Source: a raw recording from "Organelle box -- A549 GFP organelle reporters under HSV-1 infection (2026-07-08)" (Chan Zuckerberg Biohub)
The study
Live A549 human lung adenocarcinoma cells, each well carrying one GFP-tagged organelle marker, are left uninfected or infected with mCherry-tagged herpes simplex virus 1 (HSV-1) at MOI 3 and imaged on a spinning-disk confocal.

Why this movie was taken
It is one of 21 infected fields (wells B5, C5) filmed with this marker, alongside 14 uninfected fields (wells A5, D5), to build a collection of organelle reporters with and without infection. It was not chosen for what it shows. Four panels show one field: top left, GFP-tagged ATP1B3, a plasma membrane marker (maximum projection, which may not span the whole cell depth); top right, label-free phase, one plane; bottom left, the virus's mCherry, which fills infected cells, one plane; bottom right, Hoechst (DNA), one plane. Seven frames, at 0, 3, 6, 9, 12, 15 and 18 h after virus was added; 0.351 µm per pixel. Cells can move, divide or detach unseen between frames. Fluorescence has fixed contrast and gamma 0.7, and the brightest parts can saturate. Bleaching, drift and focus are uncorrected. Fields of one well may overlap and are not independent replicates.

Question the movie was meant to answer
What, if anything, happens to the ATP1B3 signal, cell shape, viral mCherry and nuclei over 18 h after virus is added, compared with uninfected wells?

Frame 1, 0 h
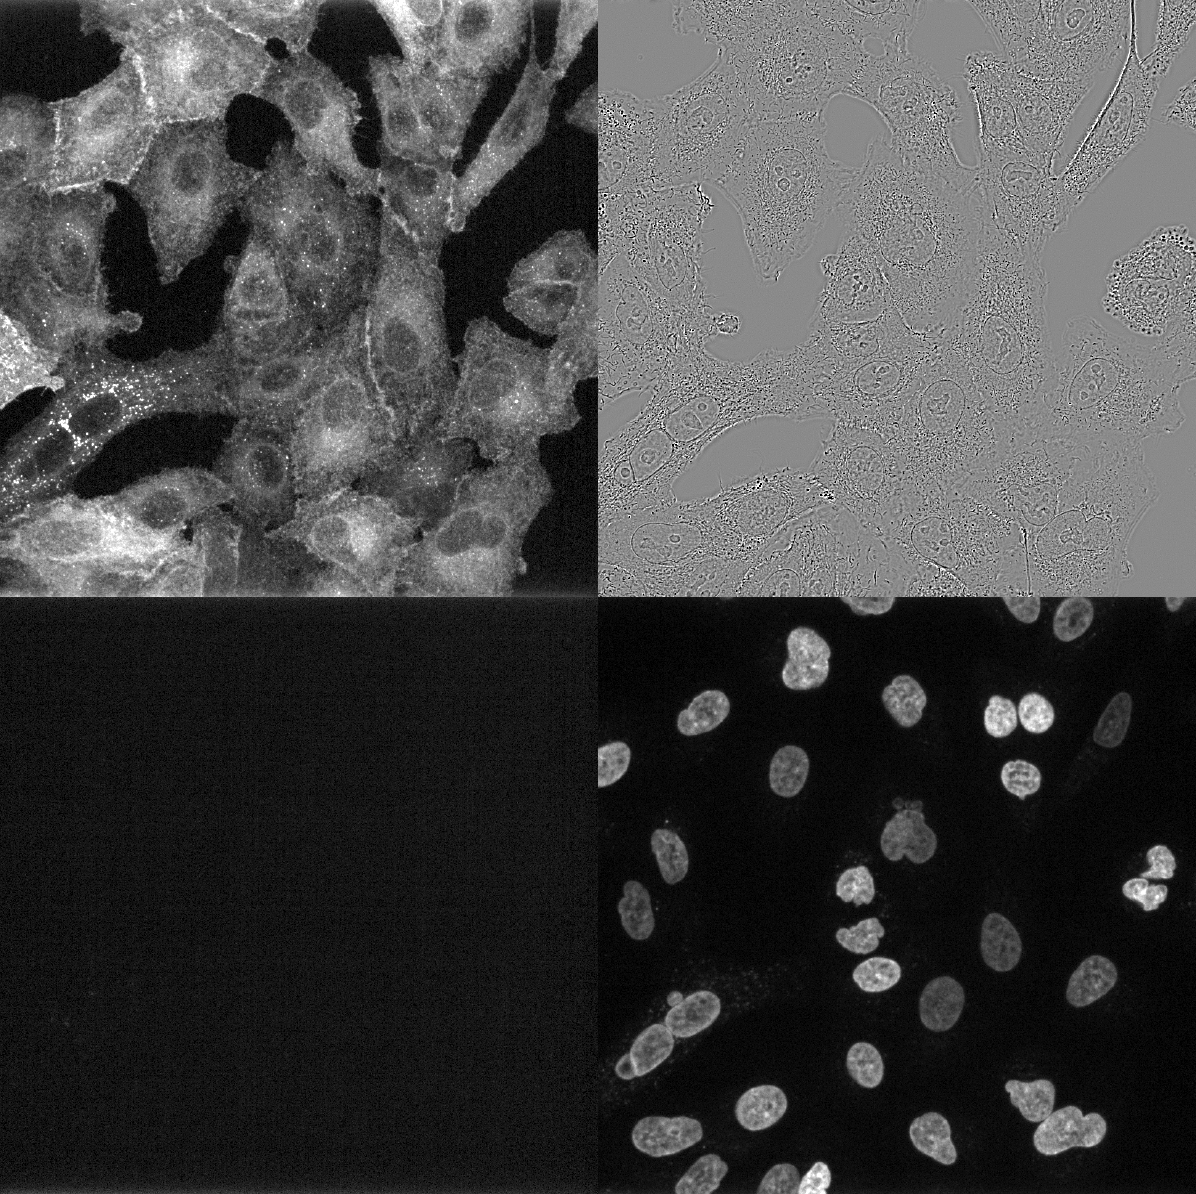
These A549 lung carcinoma cells carry GFP on ATP1B3, the β3 subunit of the Na,K-ATPase. From other work, the β subunit pairs with the catalytic α subunit in the ER and escorts it to the plasma membrane, where the pump maintains the sodium and potassium gradients and β subunits also help neighbours adhere (PMC8192048). HSV-1 fuses in, sends its capsid along microtubules to a nuclear pore, and transcribes and replicates its DNA in the nucleus. The experiment asks whether that takeover alters the pump subunit's distribution, cell shape or chromatin, with mCherry reporting viral gene expression.

At 0 h the cells are flat, spread and joined in a patchy sheet. ATP1B3 lines some cell contacts and edges, but also gives a haze over the cell bodies and around nuclei, probably upper and lower membrane projected together plus secretory-pathway protein. Levels vary between cells, and one elongated cell or pair is packed with bright puncta, perhaps endosomes or lysosomes; the brightest have faint matches in the mCherry channel, so they may be partly autofluorescent. No cell body glows with mCherry, as expected before viral expression. Nuclei have textured chromatin, and phase shows clear nucleoli. Lobed nuclei, micronucleus-like bodies and a compact pair of cells rimmed with surface blebs near the field's edge, probably recently divided sisters, already exist, so these features cannot later be credited to the virus.

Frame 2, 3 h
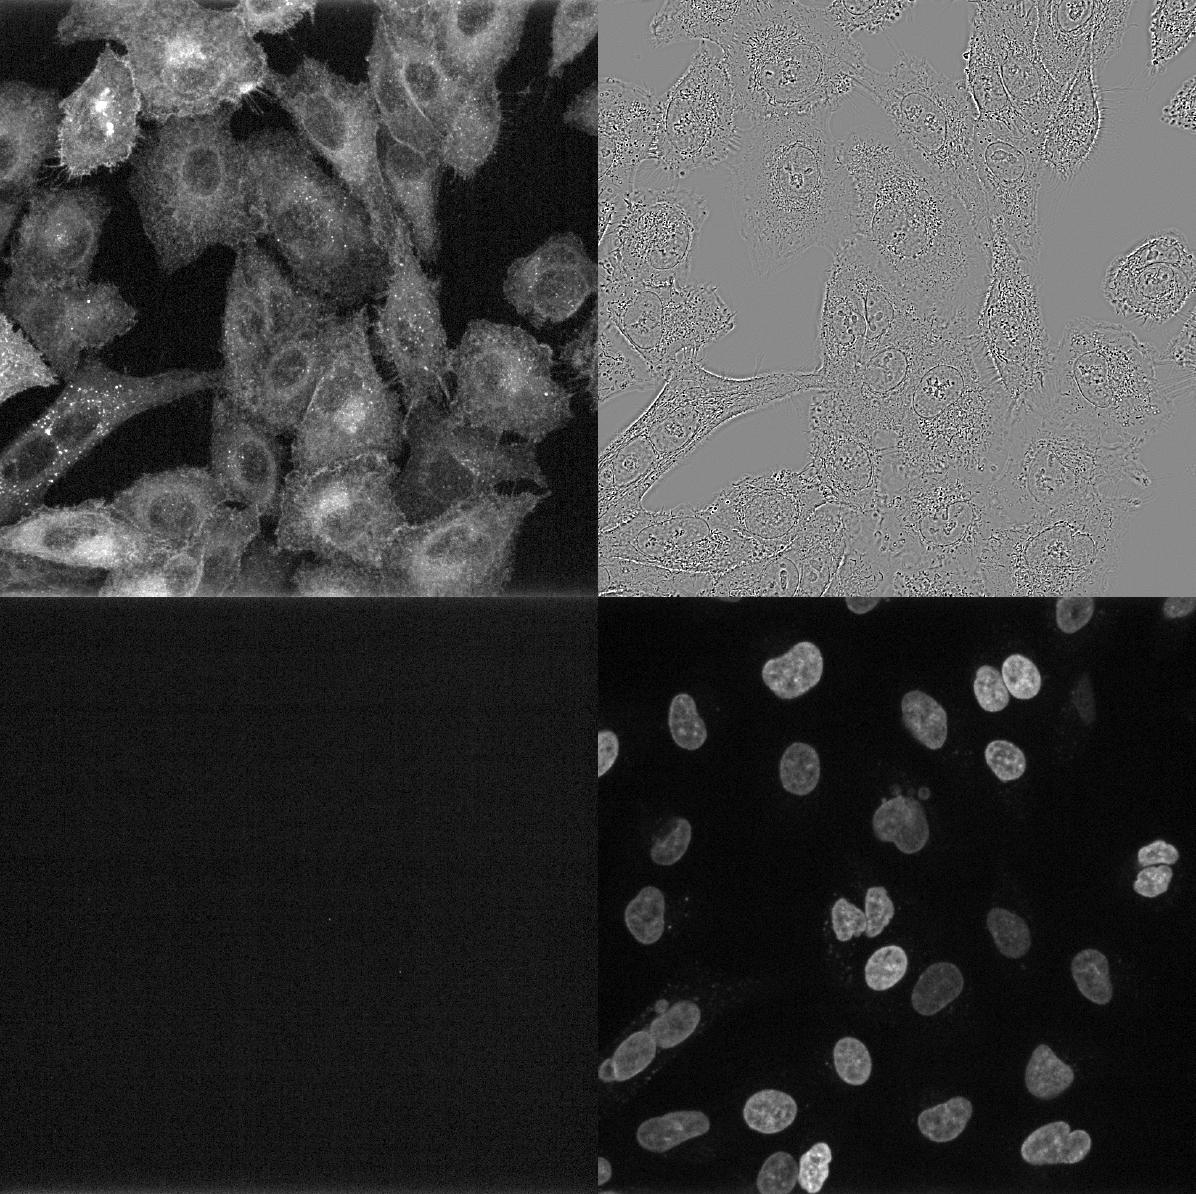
By 3 h the infection is still below detection: no cell shows convincing mCherry. From other work, HSV-1 immediate-early genes are usually on by now, but the reporter protein must be made and must mature before it glows, so this doesn't mean the cells are uninfected.

The sheet meanwhile loosens. Several straight ATP1B3-lined contacts have gone or faded, gaps open between neighbours, and some cells narrow, leaving fine spikes that are probably retraction fibres or filopodia; cells slip from about 84% to 80% of the field. The spindle-shaped cell near the upper edge shortens into a blunt body. ATP1B3 also gathers beside the nucleus in several cells, most strongly in one contracted, spiky cell, consistent with Golgi or recycling-endosome protein, although rounding would also concentrate it. Four uninfected fields spread rather than shrink over these 3 h, so ordinary motility alone is an unlikely cause, though their contact lines fade a little too. An infected field from another well has not yet retracted, so early viral effects and local handling both remain possible.

Nuclei move and turn without clear chromatin change. The compact pair has lost most of its surface blebs, so that state was reversible.

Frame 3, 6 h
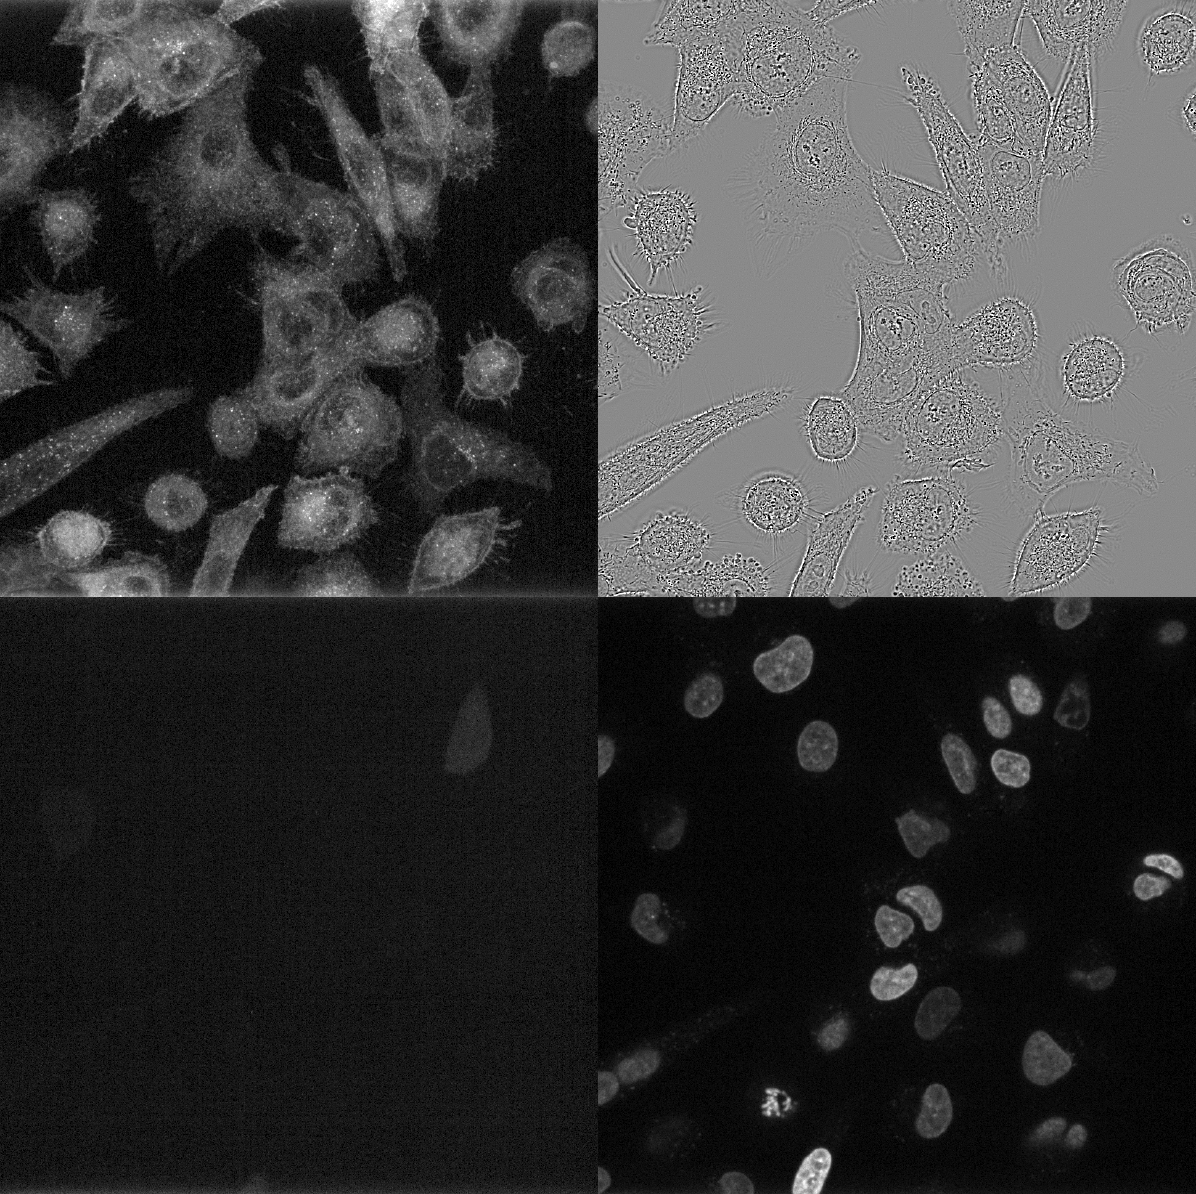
The virus's reporter first becomes visible: one tapering cell glows faintly with mCherry, a rounded cell near the opposite side of the field shows a weaker trace, and a third cell faintly enters at the lower edge. The tapering cell's nucleus, already dim at 3 h, now has dark areas inside an uneven chromatin rim. This fits viral replication compartments pushing host chromatin aside, as in other HSV-1 infected cells (PMC6832731), but mCherry alone can't show that.

The larger change is retraction. The sheet breaks into rounded and spindle cells, many trailing ATP1B3-lined retraction fibres, and cells drop from about 80% to 67% of the field while four uninfected fields keep spreading. Several nuclei dim or blur, probably as rounding lifts them from the focal plane. HSV-1 is known to round cells and break their contacts (PMC10317221). Most retracting cells lack visible mCherry, so viral action below reporter detection is the likelier explanation, although a stress from the inoculum itself isn't excluded. ATP1B3 outlines rounded cells around a punctate haze. The brightest perinuclear cluster from 3 h has dispersed, as have the elongated cell's brightest puncta.

One round cell has clumped, condensed chromatin, probably prometaphase, since uninfected fields contain similar mitotic figures; apoptosis remains possible.

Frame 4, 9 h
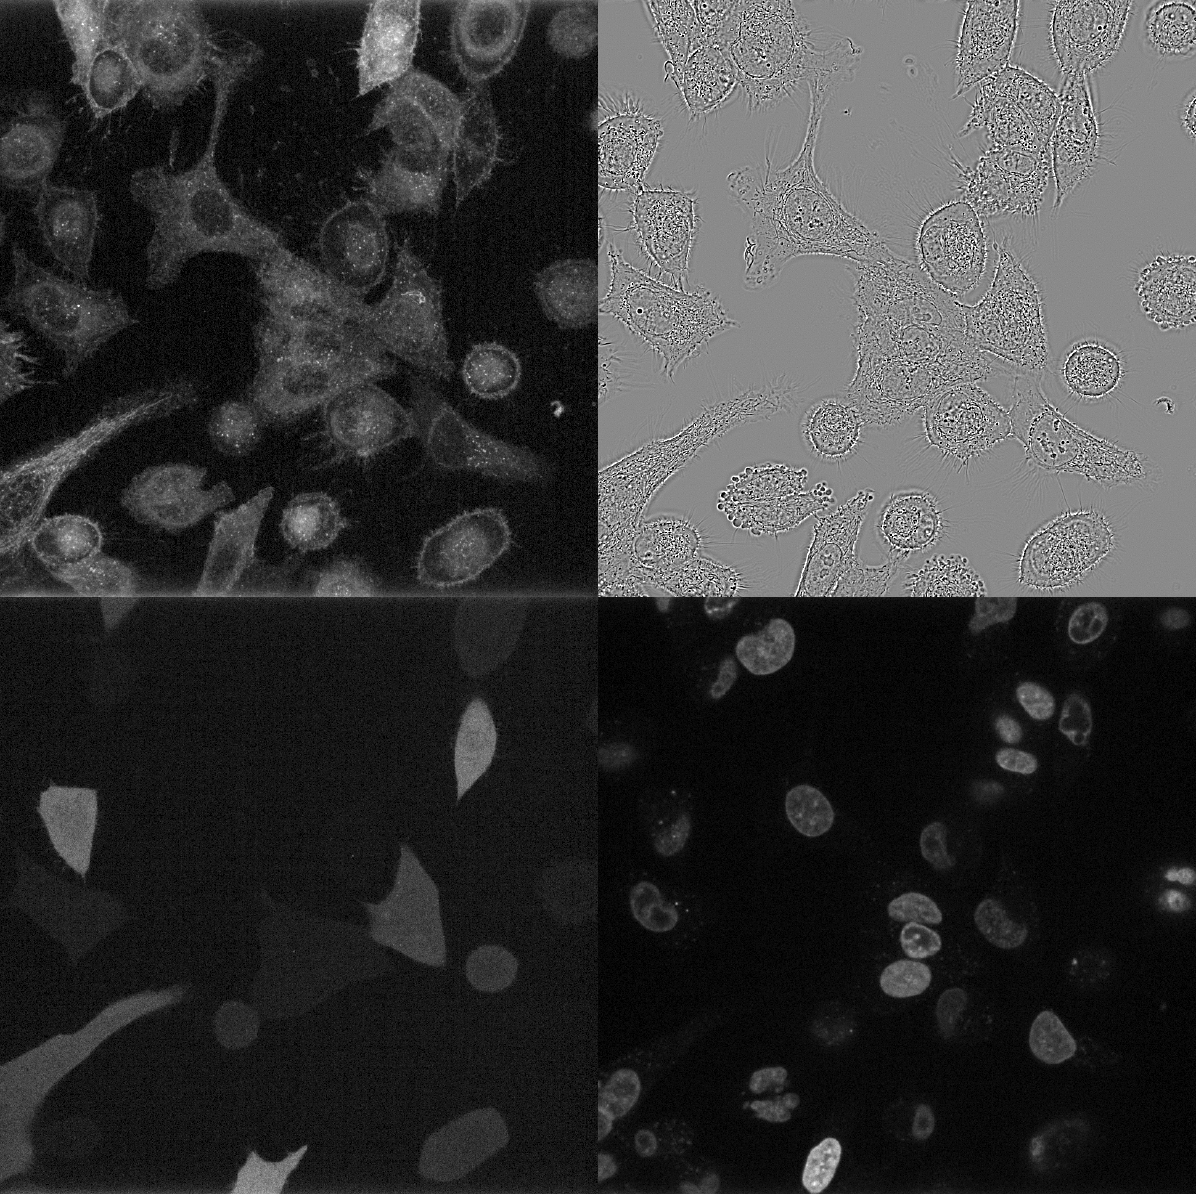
Viral gene expression is now widespread: about 15 cells carry mCherry, at very different levels, probably reflecting differences in genome dose, cell state and when expression began. Onset in single HSV-1 infected cells is known to vary by more than 3 h (PMC5671993). Several cells that rounded without visible mCherry at 6 h now show it, supporting the below-detection explanation for them. Rounding doesn't track reporter level, though. The rounded mCherry cell from 6 h is brighter yet has respread into a polygon, while an mCherry-negative flat cell has pulled in to a narrow-armed shape.

In the elongated cell, now mCherry-bright, ATP1B3 has changed from scattered puncta to long streaks, perhaps membrane folds or tubules aligned with microtubules. A bright tangle beside another infected cell's nucleus may be Golgi or endosomal tubules. ATP1B3 still rims rounded cells.

Chromatin is hollowed or pushed aside in several infected nuclei, consistent with replication compartments. A spindle cell at the lower edge keeps a bright, intact-looking nucleus and has no detectable mCherry, although a flat neighbour pressed against it glows strongly. The condensed-chromatin cell has become two blebbing daughters with a cell boundary between their DNA masses, so it was in mitosis; neither shows mCherry.

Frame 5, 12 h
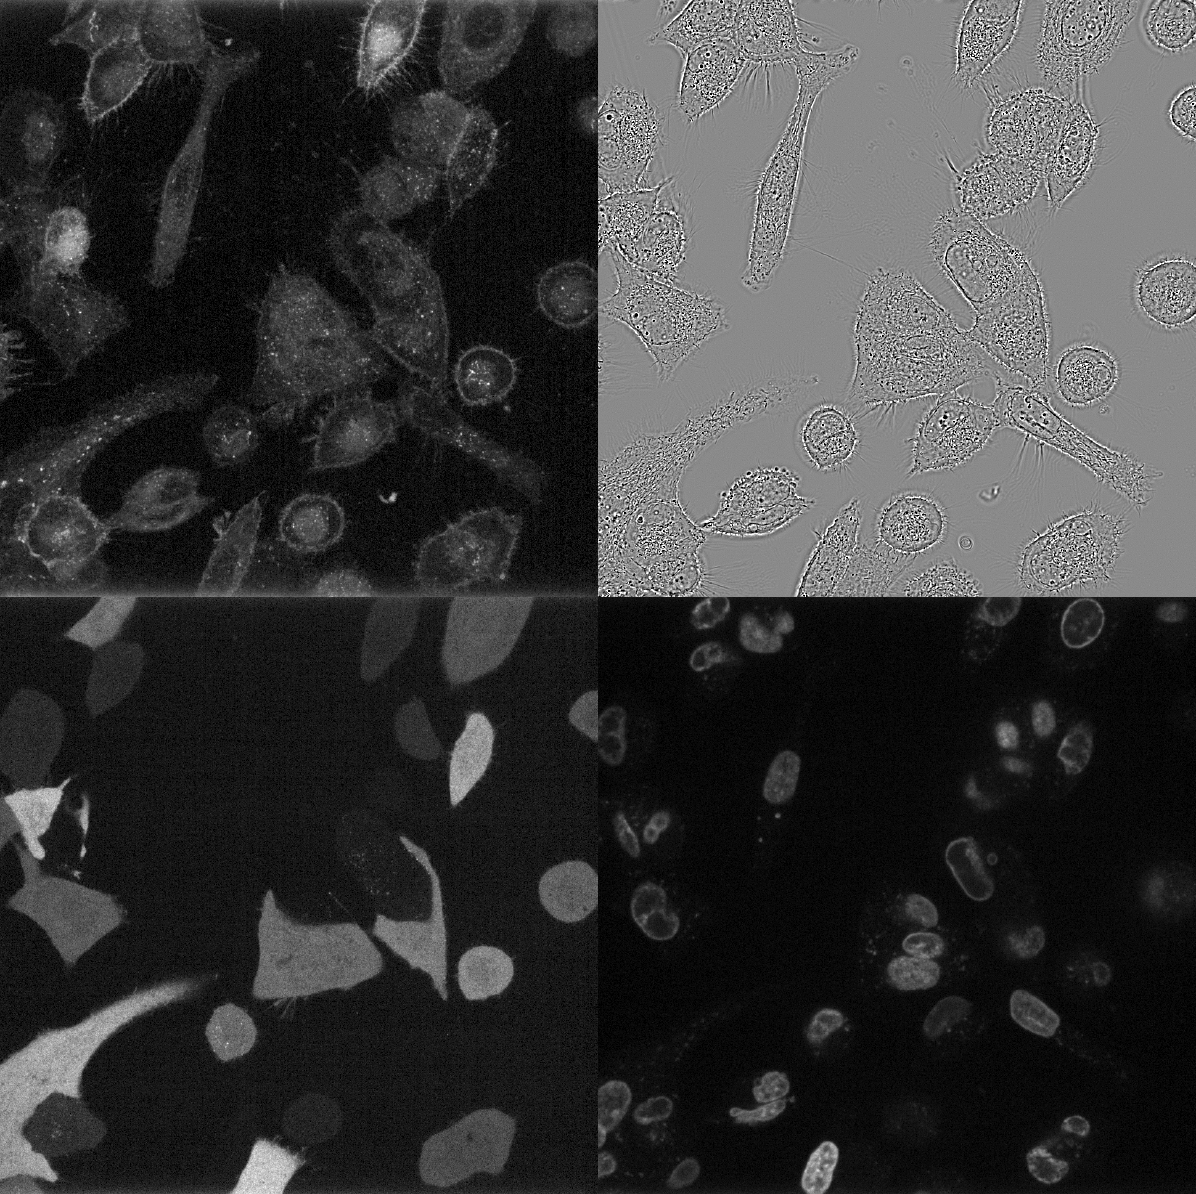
The cells are moving deeper into viral gene expression. mCherry now marks at least 20 cells, most of those in the field, newly visible in several and brighter in those already positive. More nuclei have a smooth Hoechst rim around a dim interior, consistent with replication compartments pushing chromatin outward, though this single plane can't show the compartments themselves.

Infected cells are still motile and in close contact. A neighbour with only faint, speckled mCherry now occupies much of one infected polygon's area, leaving the polygon's reporter as a wedge and thin arm. Another bright cell's mCherry is split around an ATP1B3-rich cell. Overlap or invasion could explain both.

The star-shaped cell becomes a spindle without visible mCherry and keeps a textured nucleus, so shape change still doesn't require detectable reporter. ATP1B3 persists at rims, but the elongated cell's streaks revert to puncta, making them transient. In a cell at the upper edge, ATP1B3 draws together into a bright mass beside the nucleus.

The two daughters of the dividing cell still lie side by side without mCherry. One remains blebbed and the other has tapered, each with irregular chromatin, so neither has spread out as a normal interphase cell.

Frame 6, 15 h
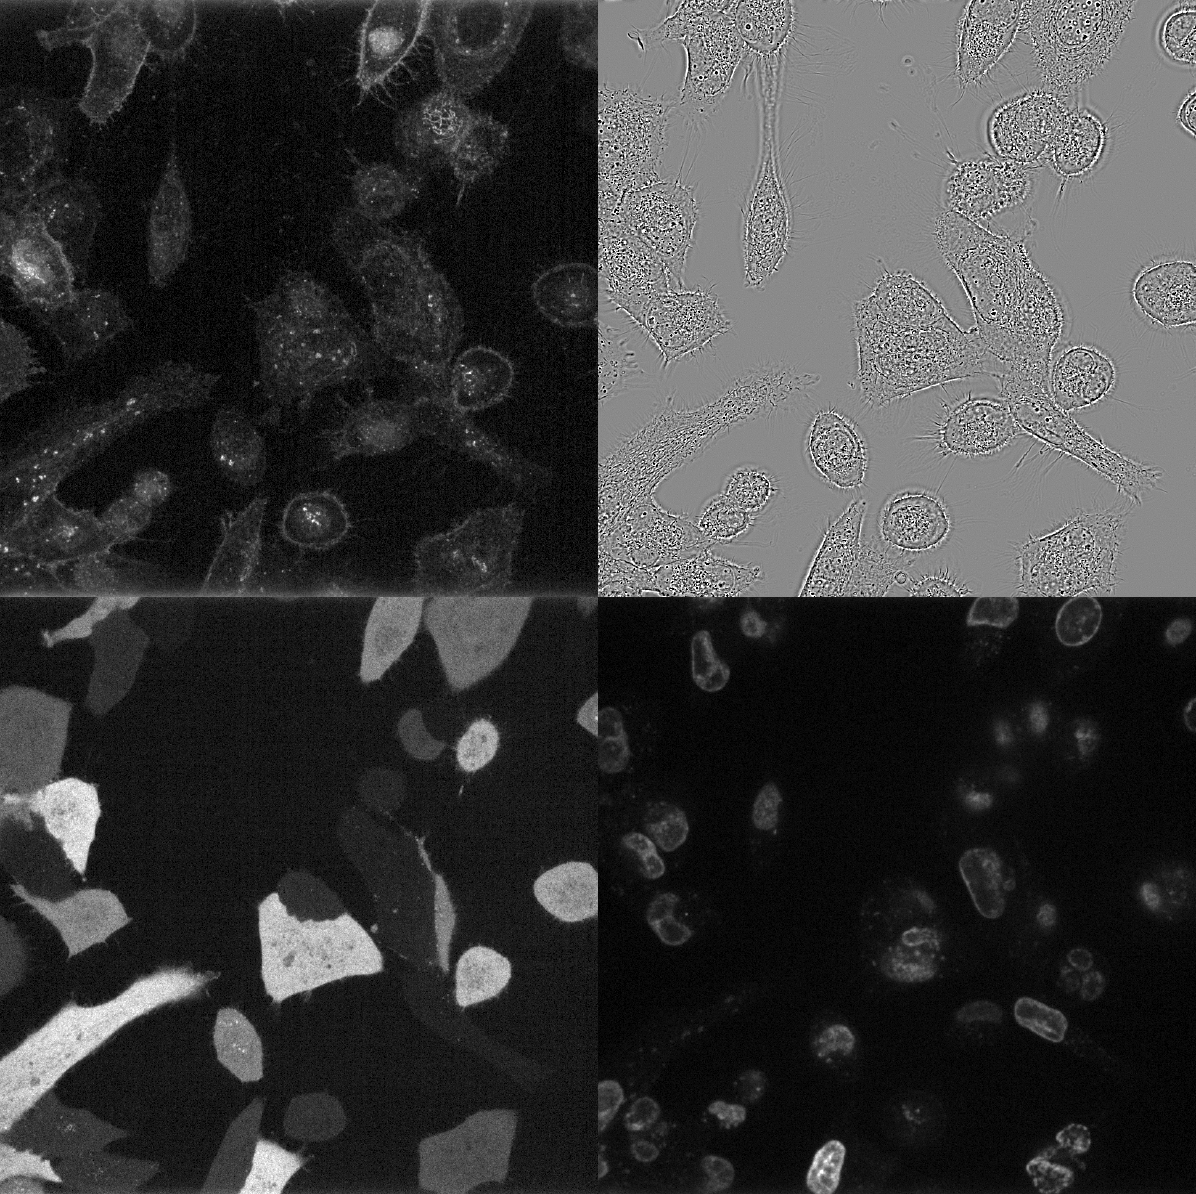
Infection is broadening and deepening: mCherry climbs steeply in the central polygonal cell, while several neighbours show a faint, even glow for the first time. These include the cell in the polygon's notch and the arm-like cell beside the large speckled one, which itself now glows diffusely. The spindle cell at the lower edge also turns positive while its nucleus still looks bright and intact, so its reporter precedes any visible chromatin hollowing. These could be slow starters from the first inoculum or infected by progeny virus; the movie can't separate these. Small mCherry-free spots in the brightest cells are probably vesicles.

The cell whose mCherry was split around an ATP1B3-rich neighbour is now a single compact body beside it, favouring overlap over invasion. ATP1B3 stays at rims, but puncta brighten in the elongated infected cell, and a meshwork gathers in a rounded cell with little mCherry, so internal clustering doesn't track reporter level. The long spindle, still mCherry-negative, contracts to a teardrop.

Infected nuclei keep their hollow rims. The two daughters of the earlier mitosis have rounded into small, joined bodies without clear mCherry. They have failed to flatten, which could mean viral rounding below reporter detection or early death.

